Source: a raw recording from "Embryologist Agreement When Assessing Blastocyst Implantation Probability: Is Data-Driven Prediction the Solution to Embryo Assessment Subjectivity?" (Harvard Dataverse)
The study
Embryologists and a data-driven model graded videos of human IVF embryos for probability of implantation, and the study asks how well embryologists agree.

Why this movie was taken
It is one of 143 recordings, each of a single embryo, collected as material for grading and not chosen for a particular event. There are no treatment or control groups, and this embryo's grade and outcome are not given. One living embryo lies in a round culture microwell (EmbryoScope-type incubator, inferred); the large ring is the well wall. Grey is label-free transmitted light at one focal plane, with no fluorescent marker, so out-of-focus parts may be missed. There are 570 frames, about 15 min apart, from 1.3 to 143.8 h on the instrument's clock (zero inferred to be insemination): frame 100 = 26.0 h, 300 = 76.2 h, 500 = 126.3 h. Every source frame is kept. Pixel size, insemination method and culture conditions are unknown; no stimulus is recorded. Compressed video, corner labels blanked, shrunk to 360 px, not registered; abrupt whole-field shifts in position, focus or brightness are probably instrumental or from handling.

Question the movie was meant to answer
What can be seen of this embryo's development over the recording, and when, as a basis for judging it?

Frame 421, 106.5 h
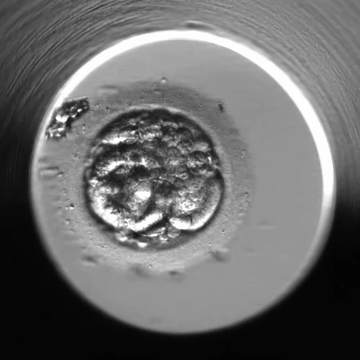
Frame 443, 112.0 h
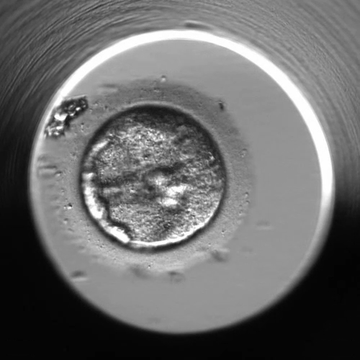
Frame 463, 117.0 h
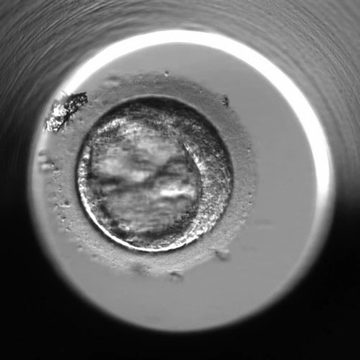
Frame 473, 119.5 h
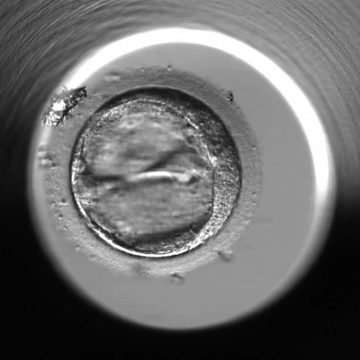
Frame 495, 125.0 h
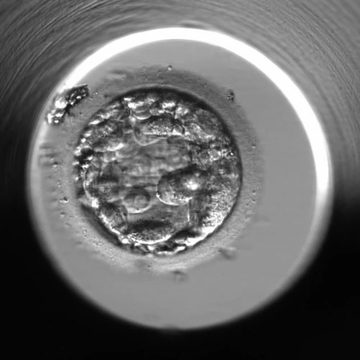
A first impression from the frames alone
A fragment-filled half of the embryo is replaced by a smooth sheet within about four to five hours, before any clear cavity opens. Frames: at 106.5-106.7 h small discrete spheres occupy roughly half of the area inside the zona and the two compacted lobes the rest. By 111.0-112.0 h one finely granular mass fills the zona, and only a thin rim of bright excluded material remains along one side. That rim looks too small to hold all the spheres. With no obvious cavity yet, the two lobes would have needed a large volume gain to fill the space alone. Inference: the outer cells may have spread over, engulfed or fused with many fragments, which would recover lost cytoplasm and help explain how so fragmented an embryo still made a blastocyst. Alternatives: spheres squeezed out of the focal plane, hidden fluid pockets swelling the mass, or some spheres being small living cells that joined late. Small spheres reappear on the same side during the collapse (127.0-131.3 h), so some may only have been covered.

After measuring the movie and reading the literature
Fragments flattened as an embryo swells, mostly unaccounted for
In one heavily fragmented human embryo a crowd of small fragments gave way to a smooth surface as the outer cells spread and the embryo swelled; one group of fragments near the edge seems to have been merely hidden, while the fate of the larger crowd could not be followed.

The decisive test, counting spheres in every focal plane, cannot be run on this recording, and one available test went partly against a simple answer: the pattern of spheres in the upper half never returns. What follows concerns one embryo.

This embryo fragmented heavily, and by 106 h two compacting lobes stood beside a crowd of small spheres. The first reader saw the crowd replaced by a smooth sheet before any cavity and suggested outer cells had spread over, engulfed or fused with fragments.

The smoothing is real and gradual, from about 108.5 to 112 h, with relief falling from 21.3 to 13.0. The microscope's focus did not drift. Projection, averaging and frame sampling did not produce it: this is a single plane with every frame kept and no repeats in the window. A single plane can, however, hide spheres that move up or down, and compression and downsizing prevent tracking them singly.

The embryo was also swelling. Three radius measures, one of them independent of texture and edge picking, rise until 113.0 h and fall in the next frame, inward in 8 of 8 sectors. Relief returns in that same step, cell outlines appear, and a clear cavity opens during re-expansion. I infer early cavitation with fluid hidden from view, followed by a contraction of a kind described in print. Swelling was not the first step: the sphere pattern was already changing at 107.5-109 h, before the radius had measurably grown. Cell spreading or compaction probably came first.

Fragment fate divides in two. Along the lower rim, small bodies vanish in the expanded state and show again in the same sector at both contractions, weakly at the first and clearly at the second, where they lie outside the cell layer. These were most likely covered, though their identity was not traced. For the larger upper crowd, few rim bodies return at the first contraction, and only briefly. Small spheres on that side after 125 h could be old or newly shed. Hiding, displacement and uptake all remain possible; uptake was not seen.

SIXD_1192 shows a similar loss by eye but not by the relief measure; two little-fragmented embryos cannot test it. The record mentions nothing of the kind and the source paper was unavailable. The nearest paper opened, a review, already states that fragments become hard to see as the cavity grows and reappear at collapse, and cites reabsorption elsewhere.

So smoothing and spreading are supported, engulfment and fusion are untested, and the new content is small: a timed single example showing that fragment loss at first swelling should not be called absorption without checking later contractions and other planes.

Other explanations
1) Engulfment or fusion of many fragments by outer cells. For: the upper pattern is not recovered and few small spheres show just after the first contraction. Against: no sphere is seen entering a cell; pattern loss is also expected from rearrangement or displacement; small spheres are present on that side at 125-127 h. About 15% as main fate of the upper crowd.
2) Spheres moved out of the one focal plane. Untestable here; likely contributes.
3) Some spheres were small living cells that joined late. No nuclei or divisions resolved; about 10%.
4) Focus, handling or repeated frames. Rejected for this window: focus controls flat, no jump before 448, no repeated frame.
5) Spheres at 125-131 h are newly shed blebs or rounded trophectoderm cells. Not excluded, especially in the upper half and cavity.

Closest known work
NEAREST, PMC8836137 (opened): review of human embryo fragments. Same: fragments commonly take no part in the blastocyst, are 'not very visible' as the blastocoel grows, and become clearly visible at collapse; it also cites time-lapse reabsorption into blastomeres (Hardarson 2002), uptake of microspheres by human trophectoderm, and debris clearance in mouse. Differs: general statements, no size and relief traces. Left as new: only a measured single example, with the upper crowd's fate open.
PMC7813684 (opened in excerpts): bovine; over 42% of expanded blastocysts had fragments in the perivitelline space, shown by mechanical hatching.
PMC6993166 (opened in excerpts): human blastocyst contractions occur from the early blastocyst stage; the excerpts read do not discuss fragments.
PMC6077517 (opened in excerpts): a severely fragmented human embryo set fragments aside and gave a live birth.
PMC10875028 (opened in excerpts): fragments can be reabsorbed by or fuse with blastomeres, at cleavage stages.
PMC8085119 (abstract opening only, not opened): apoptotic cells in mouse blastocysts eliminated by neighbours.

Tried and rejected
Canny edge density as a sphere count: flat at 16-19% whatever is seen, uninformative. Hand or blob counting of single spheres in the upper half: not separable at 360 px. First radius was texture-based and could have followed the relief it was compared with, so it was repeated two other ways. The first edge-only version jumped to another edge at 444-447 (69-70 px) and also gave no radius-relief rank correlation over 421-447 (rho -0.05, p 0.79); those frames are a tracking failure, so that correlation is not evidence either way. A tracker limited to 1.75 px per frame and a profile correlation both recovered the rise and drop; the tracker's limit spreads the drop over 448-449. Texture radius at threshold 10 picks up the zona and is useless; 14, 18 and 22 all show the drop. Profile shifts are uneven (1.5-6 px by sector at 447), so some drift or off-centre growth is mixed in. Circle fits at 461-469 are noisy and were not used. The rim peak counts are small, fluctuate by 1-2 between neighbouring frames and may include highlights on cell edges. A check failed on an import.

